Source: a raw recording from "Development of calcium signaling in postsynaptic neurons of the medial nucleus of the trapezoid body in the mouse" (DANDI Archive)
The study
The authors image calcium in neurons of the medial nucleus of the trapezoid body (MNTB), a glycinergic auditory brainstem relay driven by the calyx of Held. Slices come from mice aged one day to three weeks, spanning hearing onset at about day 12, and receive transmitter receptor agonists or trains of electrical stimuli.

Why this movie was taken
It is one of many recordings made to compare calcium signalling through different receptors across ages. Here GABA and glycine were applied to an MNTB slice from a female mouse at postnatal day 8; times and doses are not stored. Widefield GCaMP fluorescence brightens as calcium rises; the GCaMP variant and genotype are not given. Left: fluorescence, not bleach-corrected. Right: dF/F against each pixel's first 40 s, roughly bleach-corrected by region using the last 40 s (black -2.6%, dark grey none, white +7.7%), smoothed, background not subtracted. Every second raw frame is shown, pixels binned 4x4: 100 frames over 595.3 s, about 6 s apart. Motion is not corrected: paired light and dark edges suggest movement; slowly darkening cells may be bleaching; horizontal bands or uniform shifts may be optical. Scale not recorded; orientation may be altered. The recording was not selected and may be uneventful.

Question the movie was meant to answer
Does calcium in MNTB neurons change during the GABA and glycine recording at this age, and if so in which cells, when and in which direction?

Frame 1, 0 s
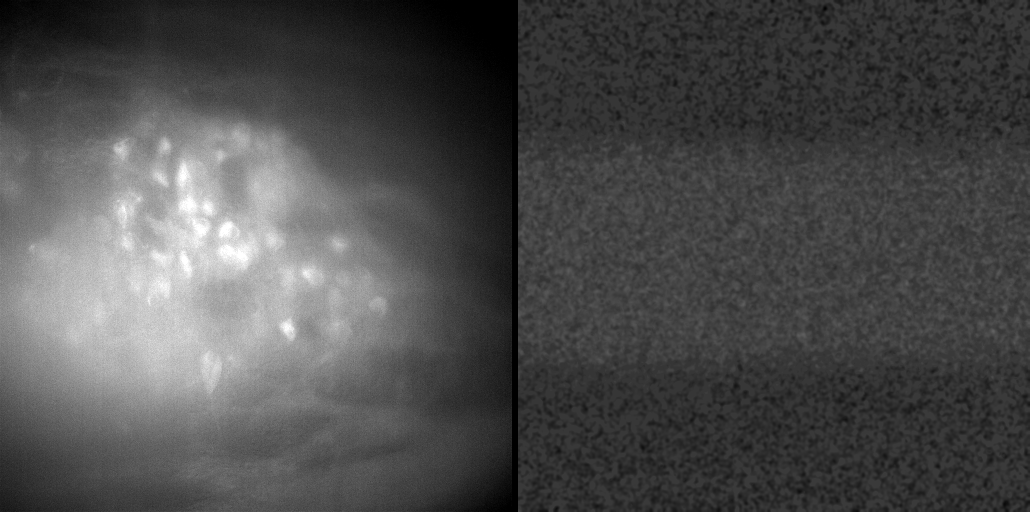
The medial nucleus of the trapezoid body (MNTB) appears here as a compact group of GCaMP-labelled cell bodies, most of them probably principal neurons, set in hazy neuropil and out-of-focus tissue. In the mature circuit, each principal neuron is typically driven by one giant glutamatergic terminal, the calyx of Held, and converts that excitation into glycinergic inhibition of other brainstem auditory nuclei. The neurons also receive GABA and glycine themselves, through chloride channels whose effect depends on internal chloride.

Postnatal day 8 precedes hearing onset and is an informative age. In many immature neurons, high internal chloride makes these transmitters depolarizing, so they can open voltage-gated calcium channels. As KCC2 lowers chloride, the same receptors become inhibitory and should raise calcium little, or even reduce it where ongoing activity sustains it. The recording asks which regime these cells are in.

At this moment the neurons look to be at baseline. Dozens of somata differ in brightness, but this could reflect expression, depth or resting calcium, so brightness alone does not identify active cells. The dF/F map shows no cell-shaped rise or fall; its broad horizontal band crosses nucleus and surrounding tissue alike, so it is probably optical.

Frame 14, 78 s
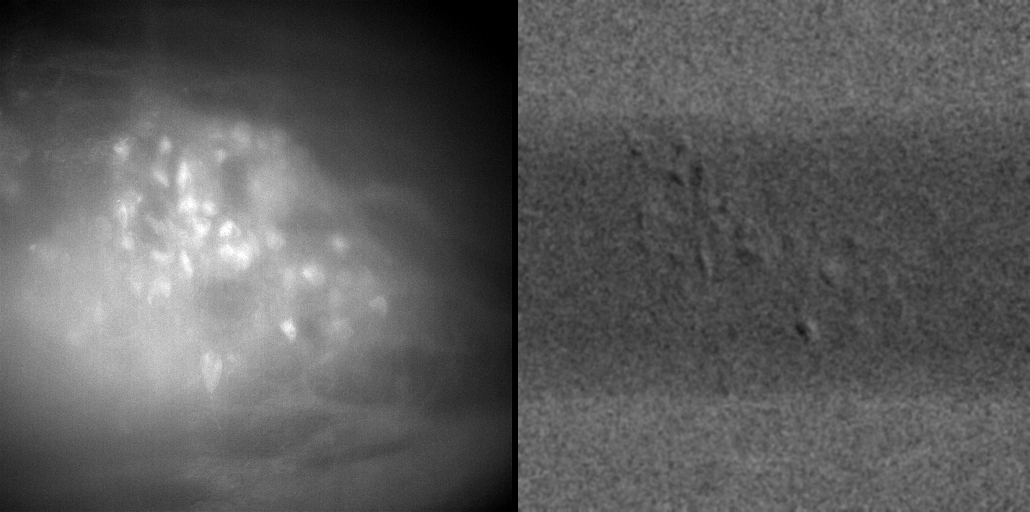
The MNTB neurons show no convincing calcium response over this interval. A GABA- or glycine-driven calcium entry strong enough to matter should brighten whole somata, probably within a few frames, yet the cells keep nearly the same relative brightness. What emerges instead, faintly at 36 s and more clearly by 78 s, is a dark edge paired with a light one on many of the brightest cells, with the same general orientation across the nucleus. That pattern fits the slice creeping slowly in its chamber, perhaps with slight tissue deformation, rather than cells gaining or losing calcium. A few somata look mostly dark, but drift and bleaching explain this as well as a fall in calcium would.

The quiet cannot yet be read as mature inhibition, because the transmitters may not have reached the slice. The bands changed strongly but span cells and surrounding tissue alike, so they remain probably optical.

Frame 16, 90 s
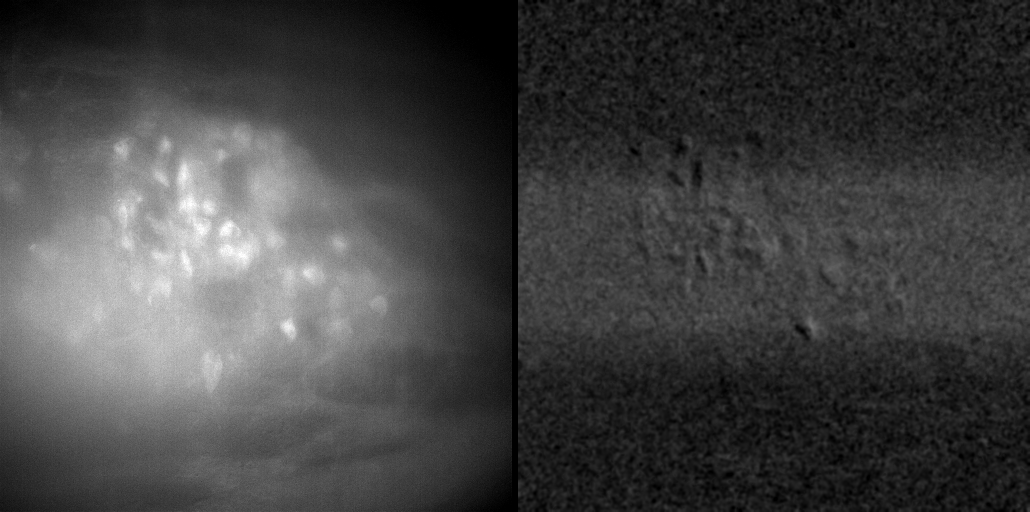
The MNTB neurons still show no convincing calcium response. Their somata keep nearly the same relative brightness from 78 to 90 s, and none brightens as a whole cell above its surroundings. The strongest local signals remain the paired dark and light edges on the brightest cells, in much the same orientation as before, so the slice has probably stayed displaced from its baseline position.

A few somata along one margin of the nucleus look darker at 90 s, with little light edge beside them. A real calcium fall there is possible, if GABA or glycine were suppressing ongoing activity, but movement, slight defocus or bleaching could also do this, and one frame cannot separate them.

The central band becoming lighter than the rest is not a population response: it reverses within 6 s and runs beyond the nucleus into unlabelled-looking tissue, as expected of uneven illumination. Small diffuse calcium changes could be hidden beneath it.

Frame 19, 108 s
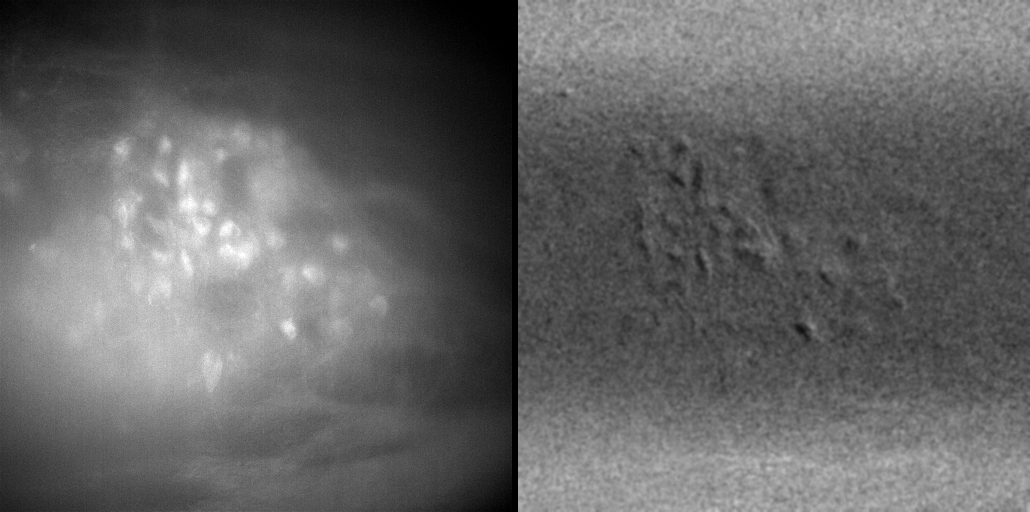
The MNTB neurons remain without a convincing calcium response through 108 s. No soma brightens or dims as a whole, and the paired edges on the brightest cells keep their places and orientation from frame to frame. The slice has not come to rest, however: it goes on creeping by a small fraction of a soma width in the direction it took from the start, which slowly feeds the edges. A transmitter-evoked transient would instead be expected to rise and then decay.

The somata along the nuclear margin that looked darker at 90 s have not deepened or spread. By 108 s several have a light edge beside the dark one, which weakens the idea that GABA or glycine lowered their calcium and favours movement, with the band's dark zone having exaggerated the effect at 90 s.

The brightening above and below the nucleus at 108 s is strongest in tissue with few labelled cells and follows the opposite pattern 6 s earlier, so it is probably optical. Whether the agonists have reached the cells is still unknown.

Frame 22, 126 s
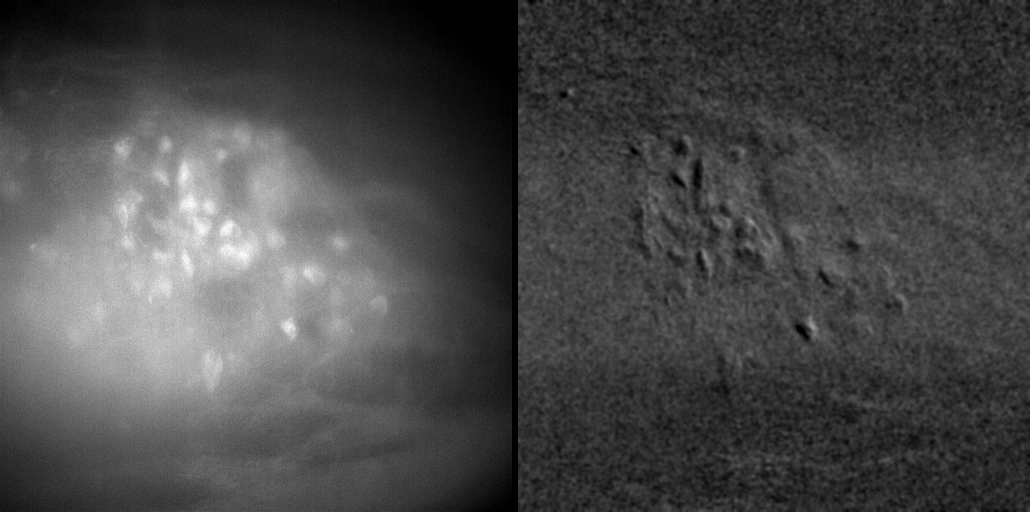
The MNTB neurons still show no convincing whole-cell calcium rise or fall through 126 s, but the tissue holding them now creeps faster, reaching about 8% of a soma width from its starting place. The paired edges sharpen on the same somata, most clearly on the bright, isolated neuron toward the nucleus's lower margin. They are stronger at both 120 and 126 s although the optical band reverses between those frames, so the band alone cannot explain them. Faint edges also appear along a process-like structure below the nucleus and along its border, as expected if soma and neuropil shift together.

In the central cluster, a few somata now look darker inside with a partial light rim. Slight defocus or deformation is the likeliest cause; a small calcium fall, or swelling from chloride and water entry, is possible but unsupported without a clear whole-cell change. Drug arrival remains unknown.

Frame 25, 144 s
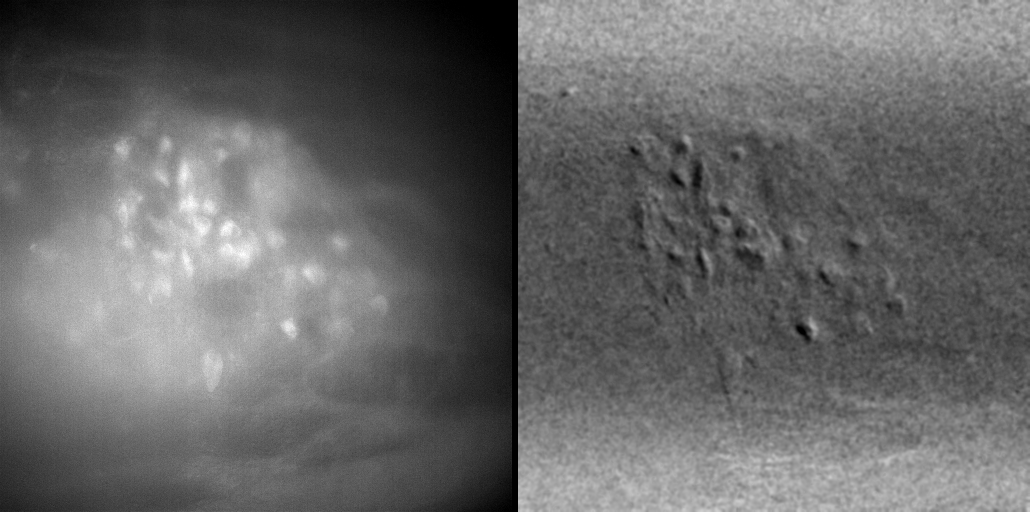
The MNTB neurons go another 18 s without a convincing calcium response: from 126 to 144 s no soma brightens as a whole cell, and the paired edges stay on the same cells. The isolated neuron near the nucleus's lower margin keeps one dark flank and one light flank, so its fluorescence has probably been displaced rather than lost. The thin dark line beside the tapered structure below the nucleus becomes clearer, and fibre-like streaks farther out persist, consistent with cells and surrounding fibres moving together.

The best candidates for a real calcium fall are the bright, clustered somata at the nucleus's centre, where a mostly dark patch persists in all four frames. It does not deepen clearly, however, and bleaching or defocus of these bright cells remains as plausible as inhibition.

The sudden brightening above and below the nucleus at 144 s spans sparsely labelled tissue and spares the somata, so it is probably optical.

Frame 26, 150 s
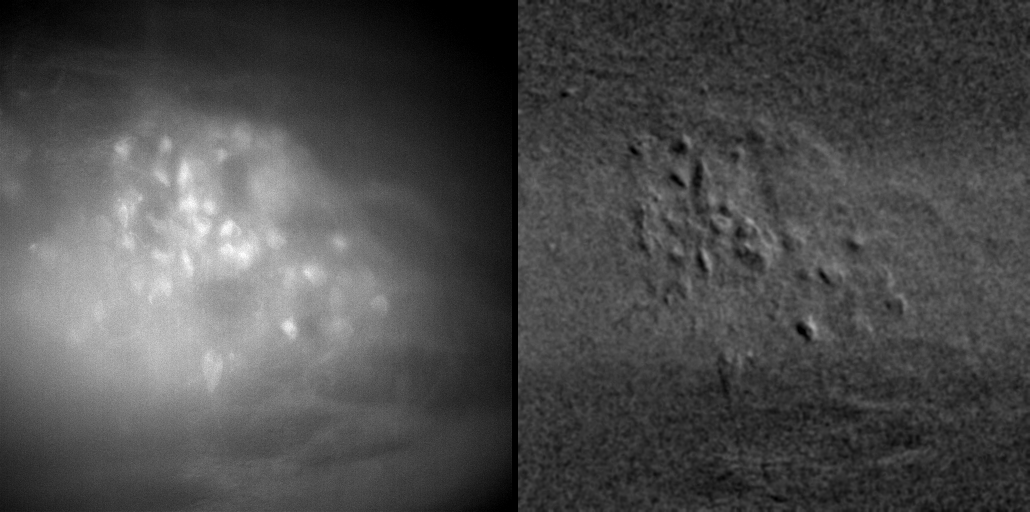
The MNTB neurons again show no convincing calcium response between 144 and 150 s: no soma rises or falls as a whole cell. The isolated neuron near the nucleus's lower margin keeps its dark and light flanks, and the dark line beside the tapered structure below the nucleus persists, so displaced tissue still explains these signals best.

The central clustered somata stay mostly dark with partial light rims, without clearly deepening even though the background around them has changed. That steadiness gives no support to a newly developing inhibition, though a small, sustained calcium fall cannot be excluded.

The tissue above and below the nucleus loses its brightening within 6 s, confirming that it was not a lasting calcium rise and was probably optical. Single brief calcium transients could fall between the frames shown, but a sustained agonist response should span several of them.

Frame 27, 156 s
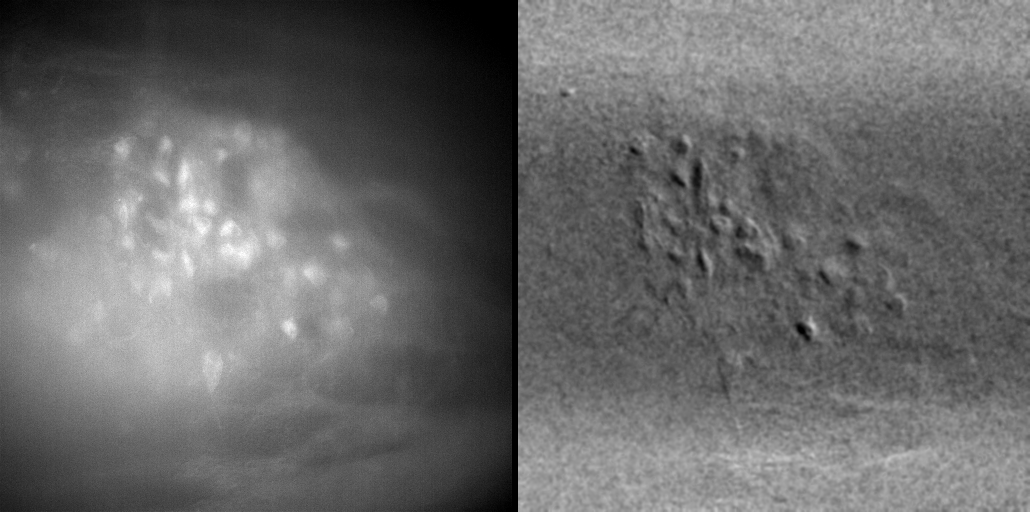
The MNTB neurons still give no convincing calcium response from 150 to 156 s. The isolated neuron near the nucleus's lower margin keeps its dark and light flanks, the central clustered somata stay mostly dark without deepening, and the dark line beside the tapered structure persists, so displaced tissue remains the best explanation.

A few somata along the upper and lateral parts of the nucleus now look slightly lighter inside or at one flank. A small depolarizing GABA or glycine response could do this, but once the tissue's creep is allowed for, none of these cells brightens beyond the noise, and the change coincides with another abrupt shift in the optical bands.

The tissue above and below the nucleus brightens again where few cells are labelled. The added light runs straight across the whole field, is about as strong in nearly unlabelled tissue as in brighter tissue beside it, and almost vanishes level with the nucleus. Camera or illumination timing would do this; calcium, which must follow the cells, would not.

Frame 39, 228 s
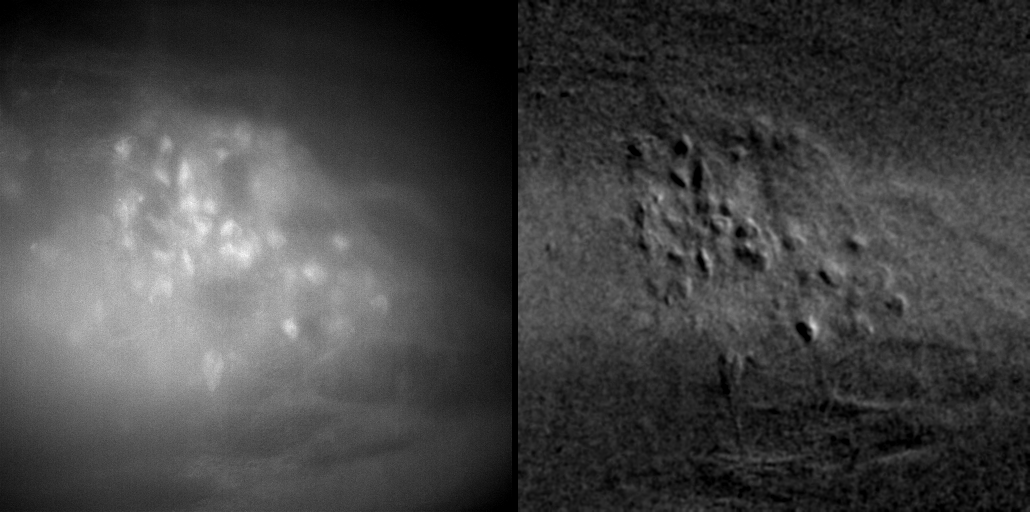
The MNTB neurons still show no convincing calcium rise through 228 s; the tissue around them goes on creeping. The light and dark flanks build on the isolated neuron near the nucleus's lower margin, on the tapered structure below, perhaps a cell with a process, and on fibres farther out. Such parallel, gradual change across unlike structures suggests continued displacement of the slice, now about 13% of a soma width from its start.

The dark patches in the central clustered somata look deeper after 192 s, but much of that is not theirs. Between 186 and 192 s somata, haze and dim tissue near the edge of the field all lose up to about 1% together, as a small drop in excitation light would produce. Beneath that step, somata throughout the nucleus lose contrast against the haze slowly and without a sharp onset. Inhibition that lowers resting calcium could contribute, but bleaching and slight defocus fit as well.

The slight lightening of upper and lateral somata at 156 s did not grow, so it gives no support to depolarizing GABA or glycine. The broad darkening outside the nucleus at 228 s resembles that at 168 s, which reversed, so it is probably optical.

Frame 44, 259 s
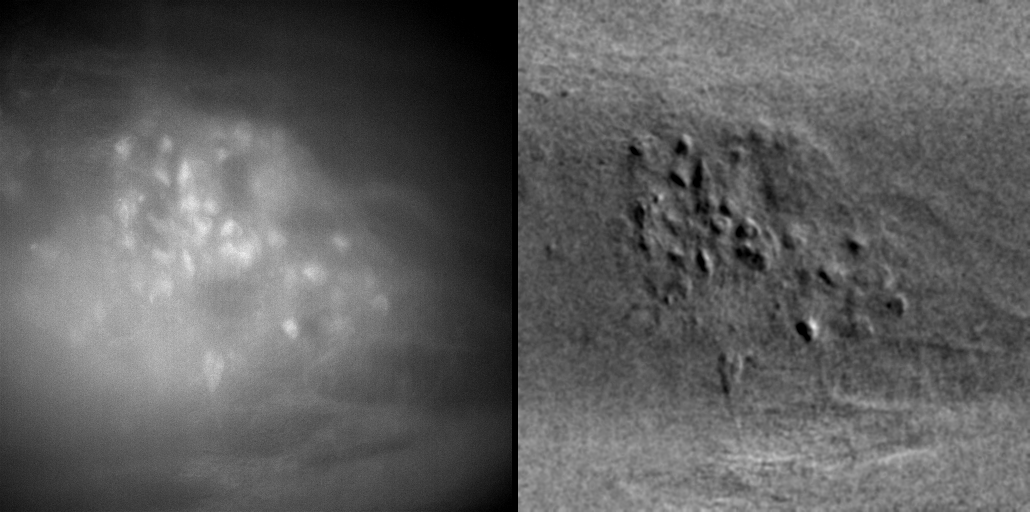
The MNTB neurons still show no convincing calcium response from 228 to 259 s. The central clustered somata keep their dark patches, and once the tissue's creep is allowed for they are still losing light slowly against the haze rather than reaching a plateau. An agonist-driven fall should have an onset and then settle or recover, so this drift favours bleaching or slight defocus, although a small, slow calcium fall cannot be excluded. The isolated neuron near the nucleus's lower margin still pairs a dark flank with a light one, which favours movement.

The tissue above and below the nucleus brightens over several frames, more gradually than in some earlier flips. A spreading agonist response should be strongest where labelled somata and neuropil are dense, yet the nucleus changes less than this sparsely labelled tissue, so the cause is probably optical.

Absence of a calcium rise need not mean absence of receptor action: if these neurons are quiet at rest, as is common for principal neurons in slices, chloride-mediated shunting or hyperpolarization could leave almost no calcium signal.

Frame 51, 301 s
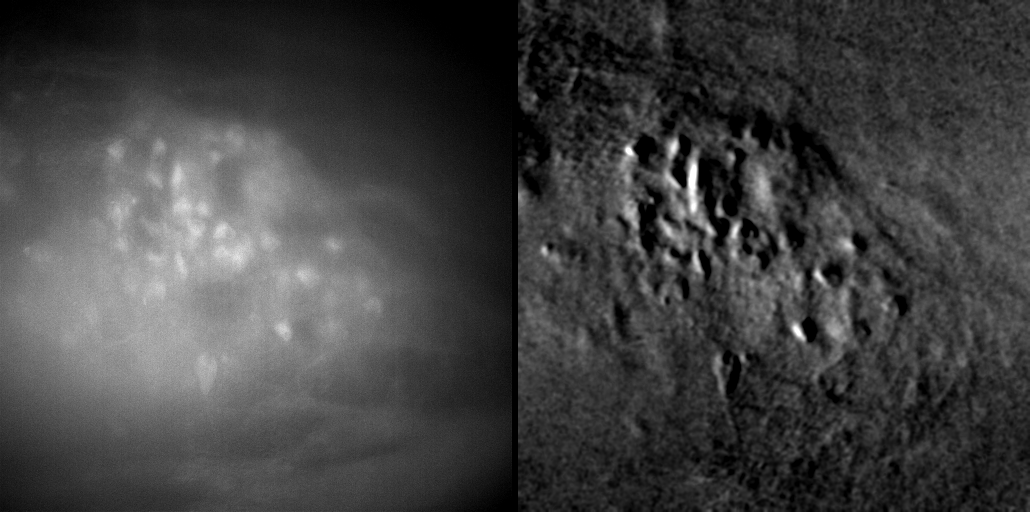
The MNTB neurons show no convincing calcium response from 259 to 295 s: the central somata keep their dark patches without further deepening, while the tissue above and below the nucleus dims and brightens again, probably optically.

Between 295 and 301 s the whole nucleus jumps. Its somata and the tapered structure below shift together by about the same distance, and the isolated neuron near the lower margin swaps its light and dark flanks, so this move is opposite to the earlier creep. The intense light streaks on elongated somata are therefore cells arriving at new positions, and the black patches largely mark places they left. A calcium wave would change brightness without carrying cell bodies along.

A change in bath flow or a touch to the chamber could cause such a jump, possibly during drug application, but that is a guess. Small calcium changes can no longer be judged at fixed positions. In the raw fluorescence, the displaced somata keep similar relative brightness, arguing against a large, widespread rise.

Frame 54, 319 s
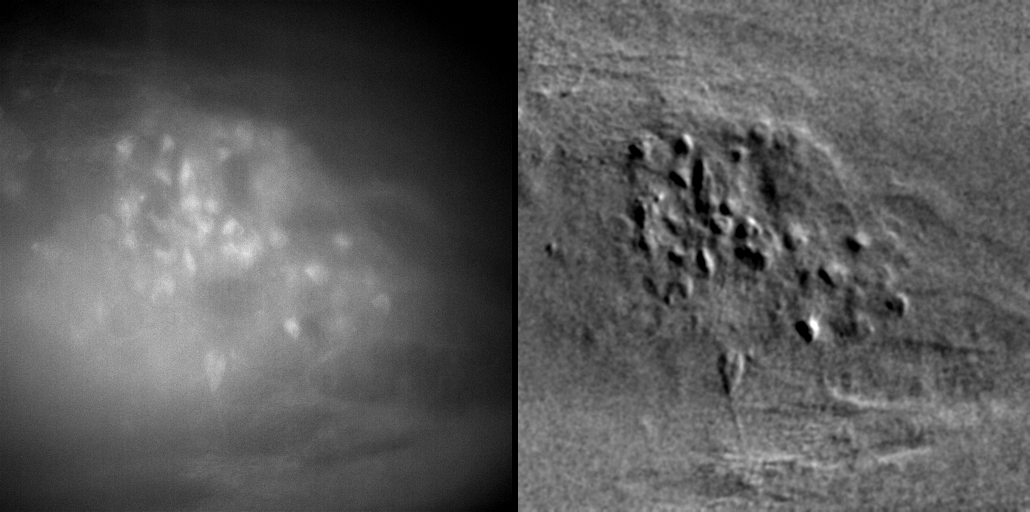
The MNTB neurons spring back within one frame and then show no convincing calcium response. By 307 s the somata and the tapered structure below have returned together, but not exactly: they settle about 8% of a soma width farther along the direction of the earlier creep. The isolated neuron near the lower margin regains its earlier flanks, dark on one side and light on the other, now stronger, and holds them through 319 s. The streaks and black patches at 301 s were therefore displaced cells, with no sign of a calcium transient.

Such quick, nearly complete recovery suggests a brief mechanical disturbance, such as a bubble or a touch to the chamber, rather than a lasting flow change. Fixed positions can again be compared cautiously, though the older creep and the new offset both remain.

Several elongated and central somata look darker than before the jump. The offset explains this, because their own light, followed to the new positions, is almost unchanged across the jump, and they do not deepen from 307 to 319 s. If the jump accompanied drug delivery, which is only a guess, no large, widespread calcium rise followed within 18 s. The brightening outside the nucleus at 319 s is probably optical.

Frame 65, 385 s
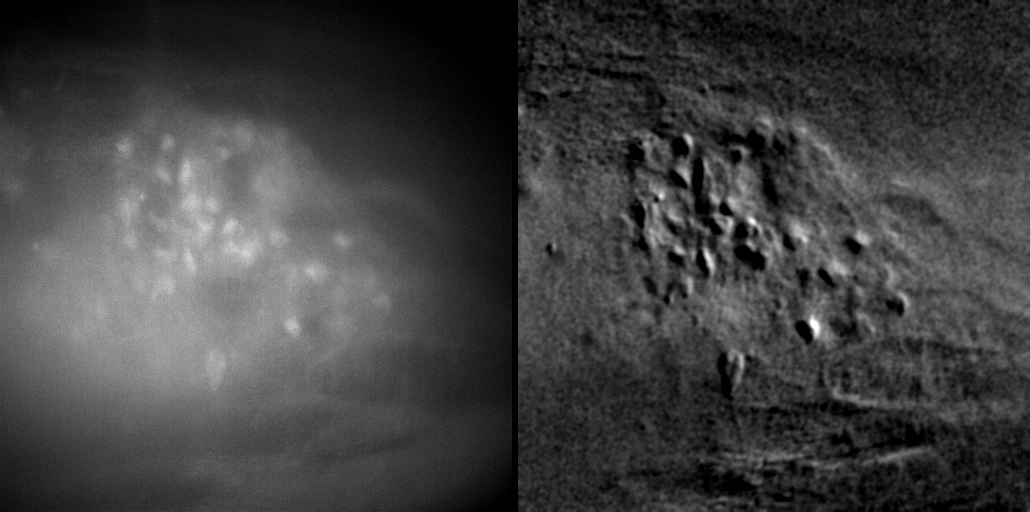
The MNTB neurons show no convincing calcium response from 319 to 385 s. No soma rises as a whole cell, and the isolated neuron near the nucleus's lower margin keeps its dark and light flanks while the slice goes on creeping slowly. Two adjoining central somata look darkest by 373-385 s, but they are not alone: once the creep is allowed for, the bright somata all fade gradually against the haze and have lost roughly 12-32% of their starting contrast. A fall shared by every cell and lacking an onset suits bleaching, perhaps with slight defocus, better than an inhibition that arrives at one moment, though a slow calcium fall is not excluded.

The soma-poor tissue between the central cluster and the tapered structure stays faintly lighter than its surroundings in several frames. Its fluorescence does not rise; it fades steadily, only a little more slowly than its neighbours. Imperfect bleach correction therefore explains it better than calcium entry into neuropil.

The tissue above and below the nucleus brightens by 349-373 s, then darkens sharply at 385 s while the nucleus changes less. Inhibition should act where labelled neurons are dense, so this fall is probably optical; it also makes the tapered structure's dark flank look deeper.

